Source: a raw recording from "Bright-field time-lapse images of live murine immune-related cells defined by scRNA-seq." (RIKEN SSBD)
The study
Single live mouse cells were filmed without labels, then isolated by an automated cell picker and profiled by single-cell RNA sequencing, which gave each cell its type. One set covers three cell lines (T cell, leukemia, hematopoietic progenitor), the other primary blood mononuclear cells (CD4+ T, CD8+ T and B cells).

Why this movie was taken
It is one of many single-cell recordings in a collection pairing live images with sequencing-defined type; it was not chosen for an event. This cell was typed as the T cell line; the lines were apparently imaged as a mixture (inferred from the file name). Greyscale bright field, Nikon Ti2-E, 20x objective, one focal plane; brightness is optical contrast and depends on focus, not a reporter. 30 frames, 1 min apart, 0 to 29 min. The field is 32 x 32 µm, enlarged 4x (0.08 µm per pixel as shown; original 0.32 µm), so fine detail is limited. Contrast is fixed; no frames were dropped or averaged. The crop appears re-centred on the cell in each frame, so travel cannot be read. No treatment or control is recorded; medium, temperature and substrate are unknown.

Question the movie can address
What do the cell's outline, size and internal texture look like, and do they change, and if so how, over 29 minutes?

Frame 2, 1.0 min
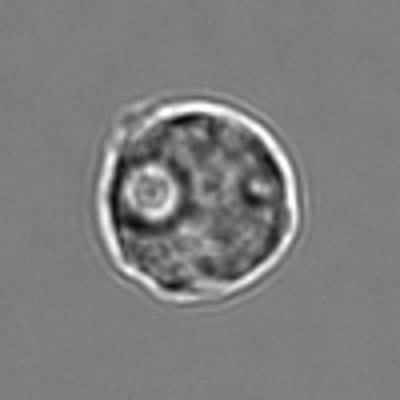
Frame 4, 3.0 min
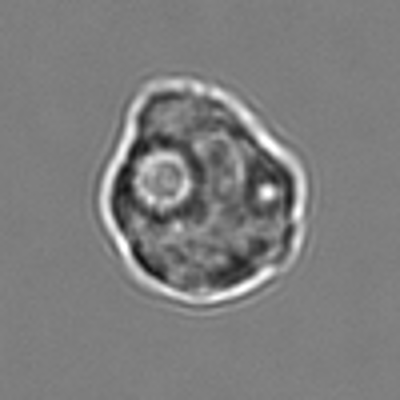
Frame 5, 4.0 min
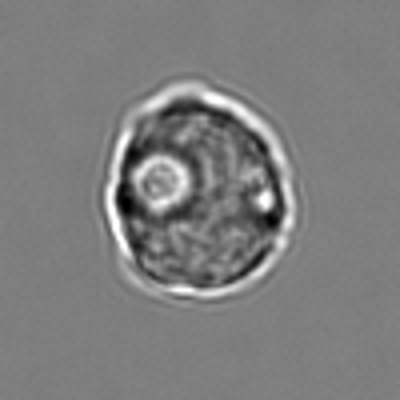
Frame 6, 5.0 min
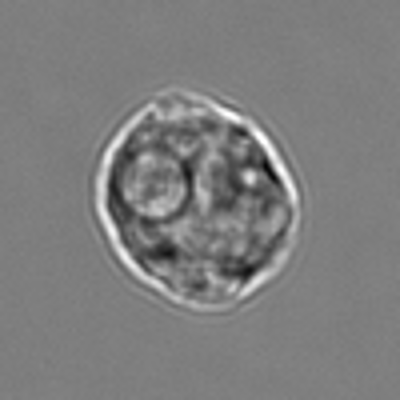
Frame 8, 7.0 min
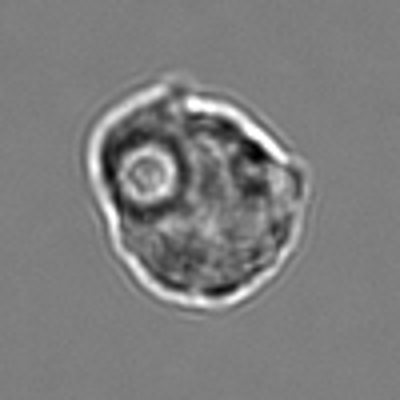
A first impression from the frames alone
Protrusions keep returning to a few cortical sites rather than arising anywhere. The notes stress that no stable front forms, but the contact sheets suggest spatial memory. By rough eye measurement, a crown, cap or fold reappears about 35 to 85 degrees around the edge from the inclusion at 1 to 5, 11, 15, 17 to 19, 21 to 23, 25 to 26 and 28 to 29 min. A second weak site roughly opposite the inclusion (about 140 to 200 degrees on the same way round) shows a cap, notch, angular protrusion or nub at 6 to 9, 11 to 15, 17 to 18 and 20 to 21 min. This second site swings with the inclusion between 12 and 15 min, so it seems to belong to the cell rather than the dish. The lobes at 24 and 29 min also share a third position. In other cells, bleb sites can be reused where cortex or membrane-cortex linkers stay weak. Here the retraction may fail to restore the same patches fully. Exceptions exist, such as the bulge over the inclusion at 16 min, and because the cell turns little, a cause fixed in the surroundings is hard to exclude for the crown.

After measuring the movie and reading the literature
T cell bulges linger; site memory is unproven
One round mouse T cell keeps pushing out shallow bulges that turn with the cell for a minute or two, but in 29 minutes of film they cluster no more than slowly changing bulges without any memory of place would.

A cell that keeps extruding from the same places would suggest that its cortex remembers earlier protrusions. The first reader proposed this for one T-line cell with a large round inclusion. Two tests decide it: whether returns exceed what slow shape change gives, and whether reused patches are weak. The first came out against needing memory, with low power; the second cannot be run, as there is no cortex marker.

The bulges are real, 0.4-1.6 µm in all 30 frames with area steady at 197 ± 7 µm². They belong to the cell in the short term: from 12 to 14 min the cap, inclusion and interior texture turn together, and over 1-2 min shape matches better in the inclusion frame in 6 of 7 pairs (0.65 v 0.22). Beyond 3 min that advantage is gone.

Of 69 peaks, 17 lie at the proposed crown (10.2 expected), 13 at the proposed opposite site (12.1) and 22 on a third side (14.9). The opposite site is mainly one run at 6-15 min. Clustering fades as persistence is allowed for: p = 0.003 with 2-min blocks, 0.023 with 3, 0.073 with 5, 0.15 with 8. The fixed frame is equally stationary.

Evidence for memory exists. At 0.6 µm, 14 of 18 episodes restart near an earlier site (block-null p 0.03-0.04), and finer shape matches between first and last thirds (r 0.70), though not with the middle third. But without elongation returns are ordinary at all four thresholds (p >=0.29), and a memoryless model matched to the measured shape persistence reproduces every statistic (returns at 0.6 µm p 0.20; peak concentration p 0.43). That model test is nearly blind: it detects added sites in 6-8% of simulations. So memory is unproven and unneeded, not excluded.

None of five other movies shows convincing cell-fixed recurrence; one T cell and the progenitor give nominal signals, and turn correction is poor in four of five. Rim shading is fixed to the microscope in all six, so a dim rim is not weak cortex. One focal plane, 1-min sampling, re-centring and about 2-pixel bulges could create or hide returns, but not the large lobes.

My inference is that much of the apparent return is lobes lasting minutes on a slowly changing oval (elongation is 70% of stationary shape). I make no claim beyond this cell. The record does not mention it and the paper was not found. The nearest opened paper, PMC5532237, already shows non-random bleb sites set by geometry and linkers; the review PMC9337749 covers cortex disruption. Nothing mechanistic is left as new.

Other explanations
1. Reuse of weak cortical patches fixed in the cell (about 15%). For: 17/69 v 10.2 peaks at site 1; 14/18 returns at 0.6 µm; r 0.70 between first and last thirds (modes >=3). Against: r is -0.08 and -0.19 with the middle third; inclusion frame no better than lab frame beyond 3 min; surrogate reproduces it (p 0.20-0.60).

2. Fixed surrounding cause, e.g. contact or flow (about 9%). For: lab-frame share 0.186 with p 0.006-0.028, as strong as the cell frame. Against: lobes follow the inclusion over 1-2 min; lab-frame surrogate p 0.19.

3. Bias from the large inclusion, flat flank at about 300-355° (about 7%). For: one of 69 peaks lies there. Against: quiet sector p 0.075; no matched cell.

4. Imaging or tracing artefact (about 4%). For: rim brightness is fixed in the lab frame in 6 of 6 movies, so a dim or broken rim is not safe evidence of weak cortex; the dip at 180-207° loses significance after shading correction (p 0.18, 0.35). Against: bulges are plain by eye and in the overlay. Re-centring removes travel, but I re-centred on the outline; 4x enlargement means 0.6 µm is about 2 original pixels; one plane misses bulges above or below and a rolling cell can mimic change; 1-min sampling can merge or miss short bulges. These could create or hide apparent returns, but not the 1-1.6 µm lobes.

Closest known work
Nearest opened: PMC5532237 (passages). Bleb sites in migrating Dictyostelium are non-random (261 blebs, 21 cells), predicted by concave geometry plus linker gradients. Same: protrusion sites tested against random placement on real outlines. Differs: confined chemotaxing amoebae; no memory of one patch.

PMC9337749 (review, passages): blebs start where cortex is disrupted, linkers are low, contractility is high or curvature is negative; a reformed cortex can lead to a consecutive bleb. Same: the mechanism class the reader proposed. Differs: no rounded T-line test.

PMC7028084 (passages): Arp3-depleted primary T cells make transient balloon-like blebs. Differs: perturbed, migrating cells.

PMC4328143 (abstract only): stable-bleb polarity. PMC2808253 (abstract only): nocodazole-treated T cells bleb with reduced persistence.

Left as new: only a description of one unperturbed cell; no new mechanism.

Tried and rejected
Threshold outline: halo noise, replaced by a rim trace. One-minute rotation null: ignores persistence. Independent-event rotation: breaks the pairing of opposite poles (smaller p, reported above). Rim dimness as cortex readout: lab-fixed shading in 6 of 6 movies. The 5-min-block test finds synthetic strong fixed-site bumps in 94% and random ones in 6% of runs, but on persistent surrogates the stationary-share test finds added sites in only 6-8%; event-clustering power is 0.99 for two sites with 25° jitter but 0.20-0.53 if only 40-60% of events use them. Many variants were run; p values are uncorrected. Cannot be run here: cortex markers, three-dimensional imaging, longer or faster filming.

